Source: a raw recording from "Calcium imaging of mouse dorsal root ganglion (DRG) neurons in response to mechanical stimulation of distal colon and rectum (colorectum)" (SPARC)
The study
The authors image whole DRGs still connected to the colorectum, in a chamber superfused with 32–34°C Krebs solution, and apply mechanical and chemical stimuli to the colorectum to characterise its sensory neurons and map where they lie in thoracolumbar and lumbosacral ganglia.

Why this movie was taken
It is one of many recordings across ganglia, mice and stimuli, not selected for what it shows. It films an L2 ganglion of a male mouse, 20 weeks, zymosan group. VGLUT2 sensory neurons express GCaMP6f (brighter when calcium rises). The stimulus, read from the file name, is probably graded distension (15 to 60 mmHg); onset times are not recorded. Only a small share of a ganglion's neurons serve the colon. Top: widefield fluorescence, reduced in size. Bottom: the same field, aligned, showing each spot's rise over baseline relative to its surroundings (black none, white 4%), lightly smoothed; it hides field-wide changes, and movement, focus shifts or debris can light it up. 175 frames, 0 to about 35 s (timed from this mouse's other recordings), one in 12 kept, so brief events can be missed. Scale unknown.

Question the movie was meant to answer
Do any neurons in this ganglion change calcium during the recording, and if so which, when and for how long?

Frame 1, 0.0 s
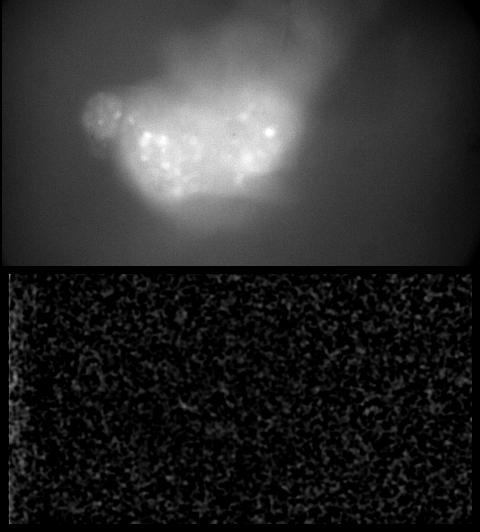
This L2 ganglion houses the cell bodies of sensory neurons, each with one axon that splits toward the periphery and the spinal cord. In those serving the colon, distension stretches endings in the gut wall, opens mechanosensitive channels and fires action potentials. Spikes that invade the soma open voltage-gated calcium channels, and GCaMP6f binds the entering calcium and brightens. In lumbosacral DRG it fades fast enough to separate spikes at up to 4 Hz (PMC6513768). VGLUT2 marks glutamatergic neurons, the vast majority of colorectal sensory neurons (PMC6513768) but also of neurons serving other tissues, so the labelled population is far larger than the colonic one. The probable graded distension asks which few cells respond; zymosan is commonly used to inflame and sensitise colonic afferents, though one recording cannot test that.

At the start the ganglion appears quiet. Bright somata cluster on both sides of its body, and a few dimmer ones sit in a small rounded lobe beside it, but their brightness may reflect indicator level, resting calcium or focal depth rather than firing. The haze is probably out-of-focus neurons and fibres, with a nerve or root likely leaving the far side. The change map shows grain, an edge artefact and one faint thin arc medial to the dense cluster, with no soma-shaped rise over any cell.

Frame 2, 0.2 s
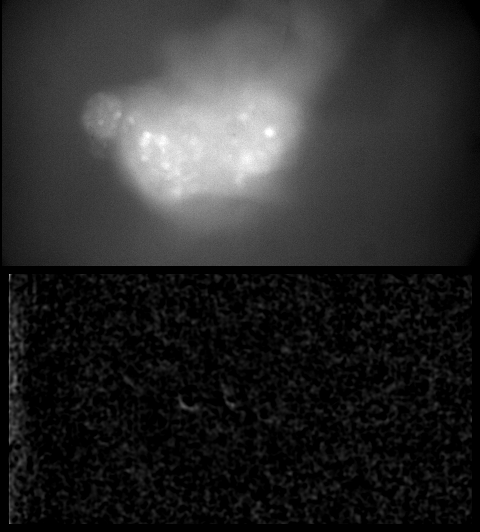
The sensory neurons still show no calcium response. Thin arcs stand out in the change map, the clearest medial to the dense cell cluster, another around a small dark spot in mid-ganglion, and a fainter streak near the junction with the small lobe. The first was already faintly present at 0.0 s. Calcium entering during spikes should spread through the cytoplasm and brighten a whole soma, whereas the arcs trace only part of a round outline nearly twice a soma's width. Disc-shaped shadows of that size also lie in the background, where there are no neurons, so the two main arcs are probably the edges of shadows cast by dust in the light path, exposed because the ganglion sits slightly away from its usual position over them. The streak is too weak to assign.

The ganglion is about 1% dimmer than at 0.0 s and the neuron-free background about 2% dimmer, a drop the map would hide. A loss shared with cell-free background means less light, not synchronised calcium loss. The bright somata keep their pattern, so nothing yet marks a colonic neuron.

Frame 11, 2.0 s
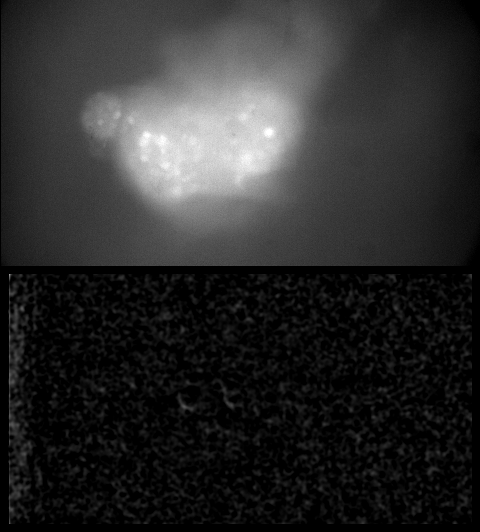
The sensory neurons remain quiet: over nearly two seconds no soma brightens as a whole above the grain, and the bright cells on both sides of the ganglion and in the small lobe keep their pattern. Many colonic afferents fire little or not at all without a stimulus, so this could be rest before distension or pressure below their thresholds. With no onset time, the frames cannot separate these. Single spikes could also raise somatic calcium too little to show.

The two main arcs persist at similar strength on the flanks facing the small lobe and fill no cell body. A brief calcium transient would largely have decayed by now, and sustained firing should light the whole soma. A held offset between the ganglion and the dust shadows accounts for a steady edge; the field also slips sideways for a single frame at 2.0 s, by a few hundredths of a soma's width. No neuron can yet be called colonic.

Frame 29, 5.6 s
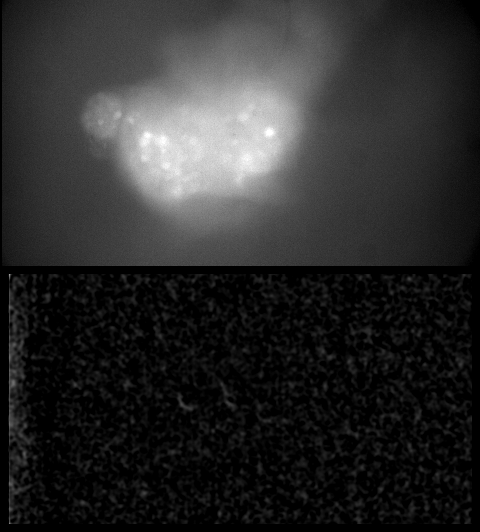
The sensory neurons stay quiet through 5.6 s. No soma in the dense cluster, on the far side of the ganglion or in the small lobe rises as a whole above the grain, and the bright cells keep their relative brightness. A burst of spikes should load a DRG soma with enough calcium to show in several successive frames, so a strong response is unlikely to have been missed here, although single spikes or calcium changes in deep, blurred cells could be.

The arcs around the two dust shadows remain on their lobe-facing flanks, wavering slightly in outline but neither spreading nor filling a cell body. If distension has begun, it has recruited no detectable neuron here. The colon may equally still be unstimulated, or this ganglion's colonic afferents may be few or out of focus.

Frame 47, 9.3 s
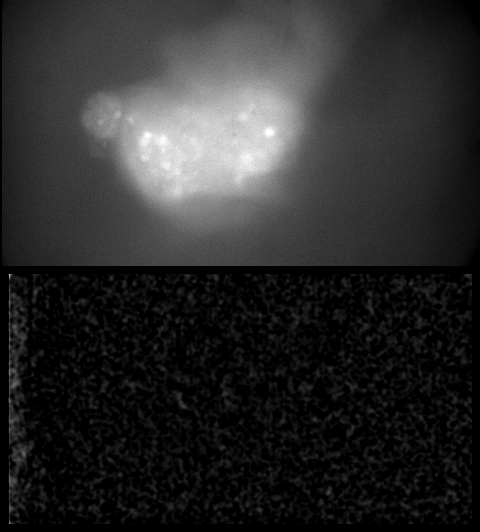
The sensory neurons still show no calcium response between 5.6 and 9.3 s. No soma in either bright group or in the small lobe rises as a whole, so there is no sign of a recruited mechanosensitive afferent. Sustained firing would be the clearest sign, but colorectal afferents near threshold give only a few spikes to a stimulus lasting seconds (PMC6513768), so weak recruitment could be subtle. The map shows only rises over baseline, so a neuron firing steadily throughout could be hidden in that baseline. The silence therefore means no detectable increase in activity, not necessarily no activity.

The arcs flicker and weaken, and by 9.3 s the one around the mid-ganglion dark spot is nearly lost in the grain, while the one medial to the dense cluster remains as a fragment. Over the same seconds the ganglion slides by less than a tenth of a soma's width relative to the dust shadows, enough to dim their exposed edges without any change of calcium.

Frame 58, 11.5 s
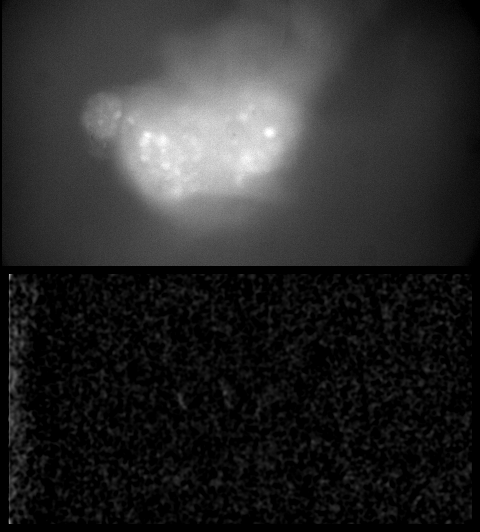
The sensory neurons again show no calcium response between 9.3 and 11.5 s: no soma in the two bright groups or in the small lobe rises as a whole above the grain. If distension is under way, it has still recruited no detectable afferent in this focal plane.

The arcs around the two dust shadows return within half a second, weaken, then reappear by 11.5 s, still as thin edges facing the small lobe. They tend to strengthen and fade together, though not perfectly, as expected if one sheet of tissue moves over both. Pulsatile superfusion or tugging through the attached nerve could make the ganglion waver like this, but the frames cannot say which. Two neurons firing in step would be expected to fill their cell bodies, and neither outline fills.

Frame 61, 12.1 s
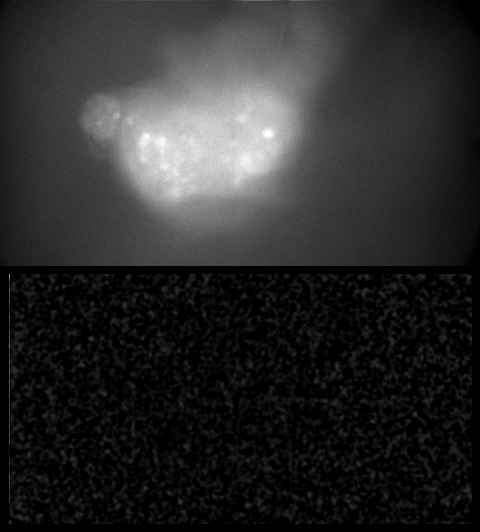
The sensory neurons remain quiet from 11.5 to 12.1 s: no soma in the two bright groups or the small lobe rises above the grain, so no distension-responsive afferent can yet be identified.

The two arcs fade within about 0.4 s as the picture jumps slightly toward the small lobe and the artefact at the field margin shrinks. The dust shadows in the neuron-free background and the field's own border jump too, and farther than the ganglion, so most of this step is the recording frame being repositioned, not tissue movement. What remains is a small shift of the ganglion over the shadows, away from the lobe. A neuron clearing calcium would change neither the margin nor the background, so this is strong evidence that the arcs do not come from spikes. The map is now mostly uniform grain, so a soma-wide rise should be easier to recognise if one comes.

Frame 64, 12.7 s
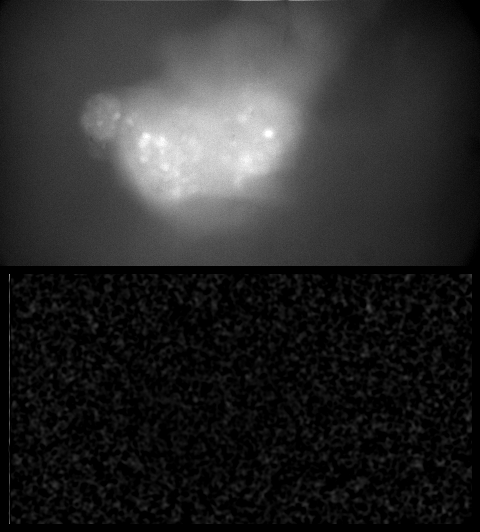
The sensory neurons stay at rest from 12.1 to 12.7 s. No soma in the dense cluster, on the far side of the ganglion or in the small lobe rises above the grain, so still no cell shows the calcium entry expected from a distension-driven burst. The arcs around the two dust shadows stay lost in the grain, so the quiet reading now rests on a cleaner map, although single spikes or deep, blurred cells could still escape it.

The picture jumps back and forth once more before settling by 12.7 s, with the bright somata keeping their pattern. The ganglion's overall brightness holds to within about 0.3%, so neither its neurons nor the light has changed level appreciably.

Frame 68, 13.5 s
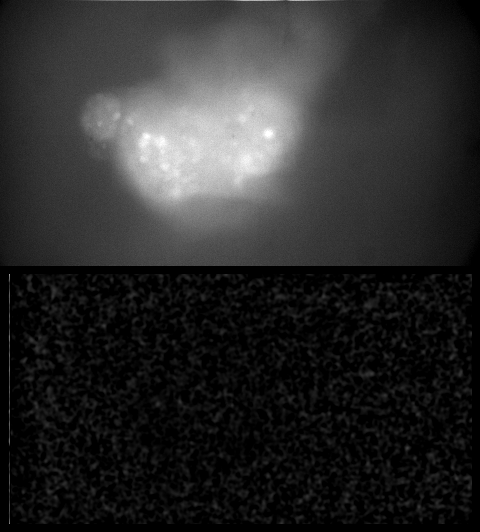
The sensory neurons stay at rest from 12.7 to 13.5 s. No soma in the dense cluster, on the far side of the ganglion or in the small lobe rises as a whole, and the bright cells keep their relative brightness, so there is still no sign of a distension-recruited afferent in this focal plane.

The change map grows slightly grainier toward the field margin beyond the small lobe, but this lies in dim background with no visible cell bodies, where a small change in light or position makes a larger fractional change. It is therefore unlikely to be calcium. The ganglion as a whole holds a steady brightness and its position has settled, so a small response would have little to hide behind here.

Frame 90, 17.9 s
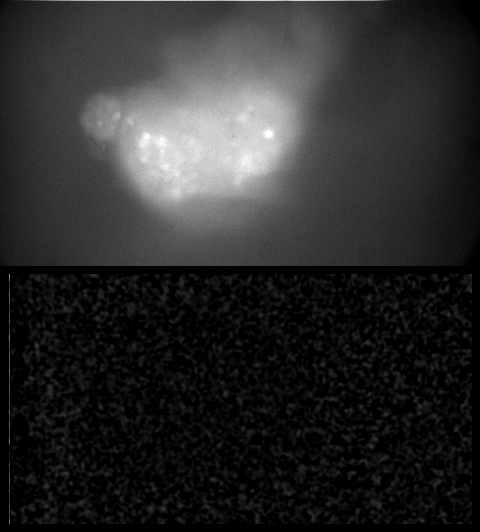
The sensory neurons stay at rest from 13.5 to 17.9 s. No soma in the dense cluster, on the far side of the ganglion or in the small lobe rises above the grain, and the bright cells keep their relative brightness. A transient of about 1% could be lost in the grain, but an afferent firing through held distension should keep its soma raised over many frames, and none does.

The arcs around the two dust shadows have not been distinct since about 12.1 s, so this silence is not masked by displacement. About half the recording has passed without a detectable response. Either the colon has not yet been distended enough, or the colonic neurons in this ganglion are few, deep or weakly activated; the frames cannot separate these possibilities.

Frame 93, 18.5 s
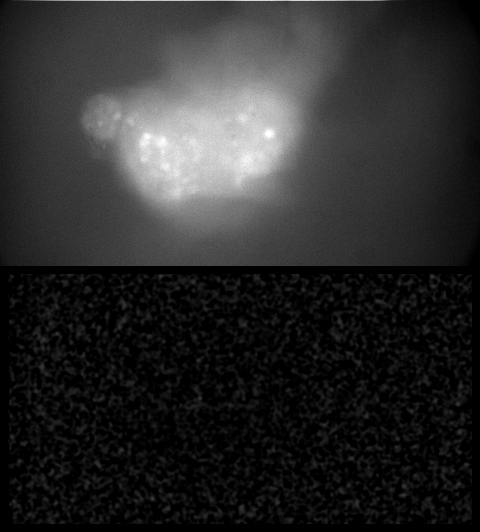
The sensory neurons stay at rest from 17.9 to 18.5 s. No soma in the dense cluster, on the far side of the ganglion or in the small lobe rises as a whole, and the bright cells keep their relative brightness. A strong burst should leave GCaMP6f raised in several successive frames, and none does. Any distension by now has still recruited no detectable afferent.

The ganglion slips away from the small lobe by a few hundredths of a soma's width around 18.3 s, while the recording frame stays put, and the line at the field margin is gone by 18.5 s. A faint speck appears near the dust shadow medial to the dense cluster. It is no stronger than grain elsewhere and fills no cell body, so noise or the shadow's edge explains it better than calcium.

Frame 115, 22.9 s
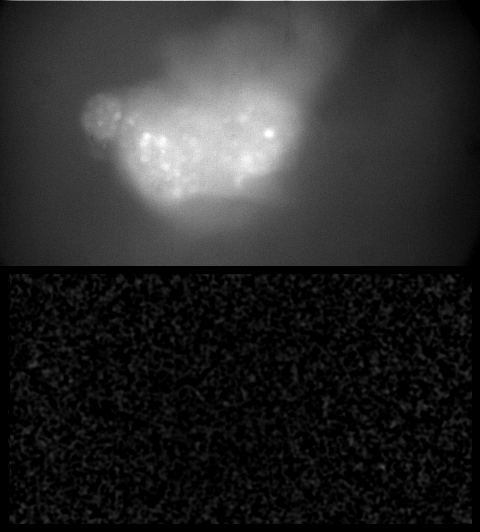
The sensory neurons stay at rest from 18.5 to 22.9 s. No soma in the dense cluster, on the far side of the ganglion or in the small lobe rises as a whole, and the bright cells keep their relative brightness. A weak single transient could be lost in the grain, but an afferent firing steadily through held distension should stay raised over many frames, and none does.

By 22.9 s faint edges lie on the two dust shadows, now on the flanks facing away from the small lobe, opposite to the arcs of the first 11.5 s. The ganglion has crept gradually away from the lobe relative to the shadows, and passing its average position would uncover the other side of each shadow; a neuron filling with calcium would have no reason to swap sides. Other faint specks, beyond the small lobe and outside the far edge of the ganglion, lie where no somata are visible. About two-thirds of the recording has now passed without an identifiable colonic neuron, though without a stimulus time this cannot be called a failure to respond.

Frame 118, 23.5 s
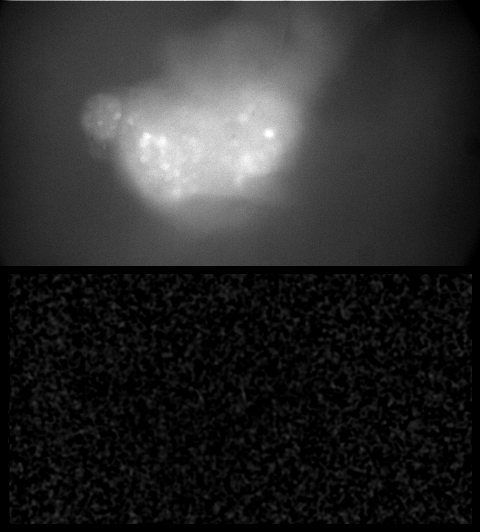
The sensory neurons stay at rest from 22.9 to 23.5 s. No soma in the dense cluster, on the far side of the ganglion or in the small lobe rises as a whole, and the bright cells keep their pattern. A strong distension-driven burst should stay visible in several successive frames. The specks beyond the small lobe and outside the far edge of the ganglion are lost in the grain, which supports reading them as noise.

Very faint short edges lie on both dust shadows, on the flanks facing away from the small lobe, and they persist at 23.5 s. Their pairing, without filling any cell body, fits the ganglion's small offset over the shadows and not calcium entry, although they barely exceed the grain. The overall brightness of the ganglion is unchanged to within about 0.1%.

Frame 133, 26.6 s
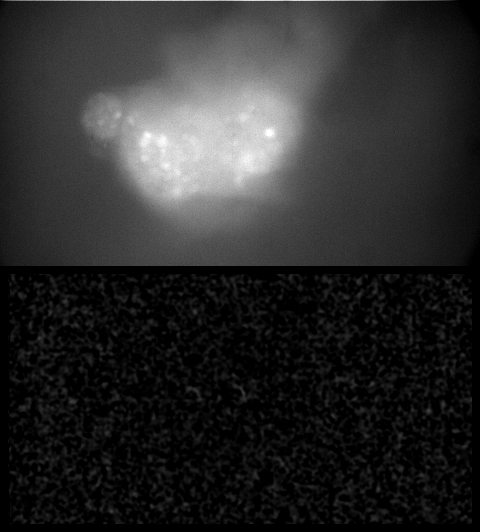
The sensory neurons stay at rest from 23.5 to 26.6 s. No soma in the dense cluster, on the far side of the ganglion or in the small lobe rises as a whole, so there is still no sign of a distension-recruited afferent. A weak, brief transient could be missed, but sustained firing should show over many frames.

The ganglion shifts by about a twentieth of a soma's width around 24.9 s and then creeps on in the same sense. The arcs on the two dust shadows clear the grain as it does so, on the flanks facing away from the small lobe, and are there again at 26.6 s with uneven strength between. That match between tissue movement and arc strength, with no cell body filling, ties them to position and not to calcium. The shift need not mark distension, since the stimulus time is unknown and the ganglion also moved earlier.

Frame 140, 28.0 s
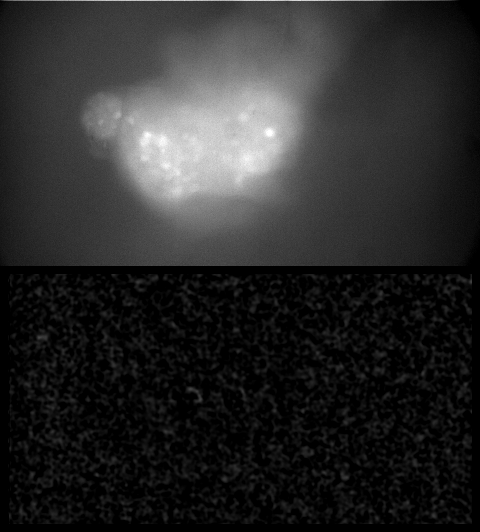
The sensory neurons stay at rest from 26.6 to 28.0 s. No soma in the dense cluster, on the far side of the ganglion or in the small lobe rises as a whole, so no colonic afferent can be identified yet. From about 27.4 to 28.0 s the whole field dims, the ganglion by about 1.4% and the neuron-free background by 3 to 4%. Calcium falling in neurons could not darken empty background more, in proportion, than the ganglion itself, so this is a dip in stray or illuminating light.

The arc on the dust shadow medial to the dense cluster is clear by 27.6 to 28.0 s, while the one around the mid-ganglion dark spot weakens. GCaMP6f is largely kept out of the nucleus, so a real response might form a ring, not a filled disc, but this arc stays open, is too wide for a soma and lies on the edge of a fixed shadow. It is therefore not evidence of calcium in a neuron.

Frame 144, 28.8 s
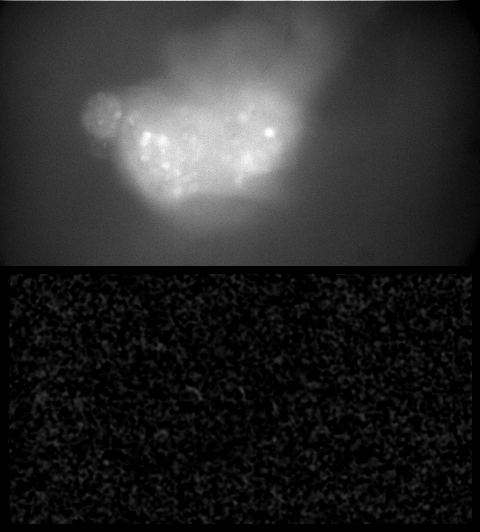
The sensory neurons show no convincing calcium response from 28.0 to 28.8 s. No soma in the dense cluster, on the far side of the ganglion or in the small lobe rises as a whole, and a strong distension-driven burst should have lasted through several frames. The field-wide dip in light largely lifts by 28.2 s, in the background as well as in the ganglion.

The arcs on the two dust shadows persist, and a short, faint edge appears about 28.4 to 28.6 s beside the brightest soma on the far side, where a third faint shadow lies; that cell does not brighten. A faint ring-like mark in the dense cluster, strongest at 28.8 s, is closer to soma size and could suggest cytoplasmic GCaMP6f around a nucleus. The brightness there rises only about 0.5% over its surroundings, and the mark is no stronger than chance specks in the empty background, so it cannot count as a response.

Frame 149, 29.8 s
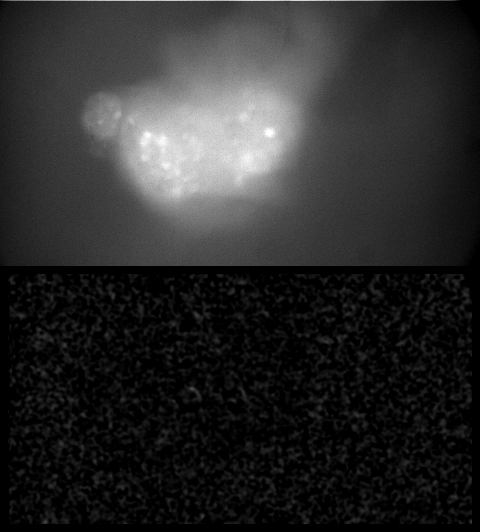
The sensory neurons stay at rest from 28.8 to 29.8 s. No soma in the dense cluster, on the far side of the ganglion or in the small lobe rises as a whole, and a strong distension-driven burst should have shown in several successive frames. The ring-like mark in the dense cluster breaks up at 29.0 s and is lost in the grain by 29.2 s; faint patches near the same place later in the interval are no stronger than noise. It was therefore probably noise, although a very weak transient there cannot be excluded.

The arcs on the two dust shadows persist throughout, facing away from the small lobe, without filling a cell body or closing into a ring. Their shape varies from frame to frame within the grain. The ganglion has nearly stopped moving over the shadows, which fits arcs of steady strength. The edge beside the brightest far-side soma is no longer distinct by 29.8 s, and that cell has not brightened.

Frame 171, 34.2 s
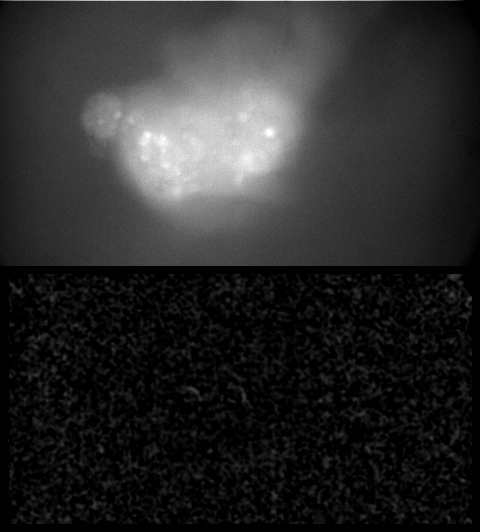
The sensory neurons stay at rest from 29.8 to 34.2 s, almost the end of the recording. No soma in the dense cluster, on the far side of the ganglion or in the small lobe rises as a whole, and the bright cells keep their relative brightness. A soma-wide transient of about 4% would stand well clear of the grain here, 2% would be near its limit and 1% would usually be lost. An afferent firing strongly through held distension should therefore have shown.

The arcs on the two dust shadows waver, then are both distinct at 33.4 and 34.2 s, still as open edges facing away from the small lobe, with the ganglion now nearly still over the shadows. A faint patch at 34.2 s lies in the dark field corner, away from any neuron.

No neuron has shown a convincing calcium response so far. Ineffective or absent distension, few colonic neurons here, or cells too deep or weakly active to detect all remain possible; the silence says nothing about zymosan's effect.

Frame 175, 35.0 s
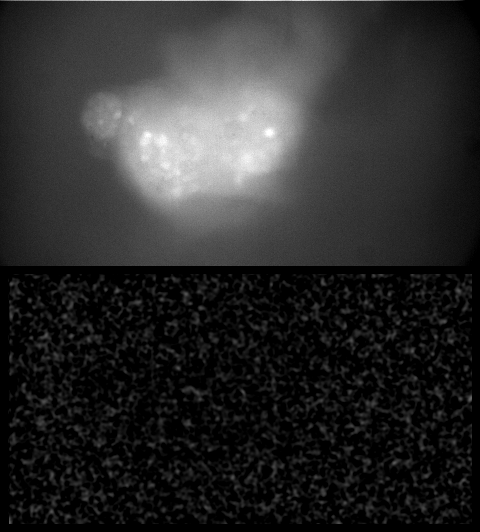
The sensory neurons end the recording at rest. From 34.2 to 35.0 s no soma in the dense cluster, on the far side of the ganglion or in the small lobe rises as a whole, and a strong burst should have stayed visible over these successive frames.

The arcs on the two dust shadows persist as open edges to the last frame, against grain that is about half as strong again at 35.0 s across the whole map, including background with no neurons. The same coarse grain marks the first frame, so it is probably because smoothing has fewer frames to draw on at either end, and it is not activity.

The recording therefore identifies no distension-responsive neuron and gives no response duration. Brief or weak activity, and steady firing hidden in the baseline, remain possible.

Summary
An L2 ganglion holds the cell bodies of sensory neurons, a few of which serve the colon. Distension opens mechanosensitive channels in their gut endings. Spikes that reach the soma admit calcium, which GCaMP6f reports. In this movie that pathway gave no detectable somatic response. From 0 to 35.0 s, no soma in the dense cluster, on the far side or in the small lobe rose as a whole.

Thin arcs medial to the dense cluster and around a mid-ganglion dark spot are not neurons. They trace round shadows, wider than a soma, that match shadows in the neuron-free background and are probably dust in the optics. The arcs lay on the flanks facing the small lobe until about 11.5 s, faded by 12.1 s, and re-emerged on the opposite flanks from about 22.9 s, clearly from about 24.9 s. Over the recording the ganglion drifted by roughly a quarter of a soma's width across the shadows, mostly one way, away from the lobe, so it passed its average position in mid-movie and the arcs changed sides. A field-wide dip from about 27.4 to 28.0 s darkened empty background proportionally more than the ganglion, so it was light and not calcium.

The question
No neuron changes calcium convincingly, so there is no cell, onset or duration to name. The movie answers the question partly. A soma-wide transient of about 4% lasting around a second would have stood out, 2% is near the limit and 1% would usually be lost. Strong responses in focused cells are therefore unlikely, but brief events between kept frames, weak or deep responses, and steady firing hidden in the baseline are not excluded. That matters because colorectal afferents near threshold fire only a few spikes to a stimulus lasting seconds (PMC6513768). The faint ring in the dense cluster at 28.8 s, a rise of about 0.5%, is no stronger than noise in empty background. The map can show real responses: in a T13 distension recording from another mouse several somata light up as filled discs. Without stimulus times, unresponsive neurons cannot be told from an undistended colon, and no effect of zymosan can be judged.

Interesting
1. The small rounded lobe contains several somata, dimmer than those of the main cluster. It could be an accessory cluster of sensory neurons, or part of the ganglion bulging through a torn capsule. The somata are fairly clear, their origin is not. Sensory-neuron staining, capsule staining and colonic retrograde tracing would test this.

2. A few somata stay much brighter than their neighbours throughout. They may express more GCaMP6f, hold higher resting calcium or simply lie in focus. The persistence is clear, the cause unknown. A calcium-independent reference fluorophore, ratiometric imaging and a focal stack would separate these.

3. The ganglion creeps steadily away from the lobe, roughly toward where its nerve or root seems to leave, with small jumps around 18.3 and 24.9 s. Colonic movement pulling through the attached nerve is one possible cause; slow relaxation of the tissue or chamber, or superfusate flow, are others. The drift is well supported because the fixed shadows serve as a ruler, but its source is unknown. Recording colonic pressure with the images, then pausing flow or slackening the nerve, would test it.

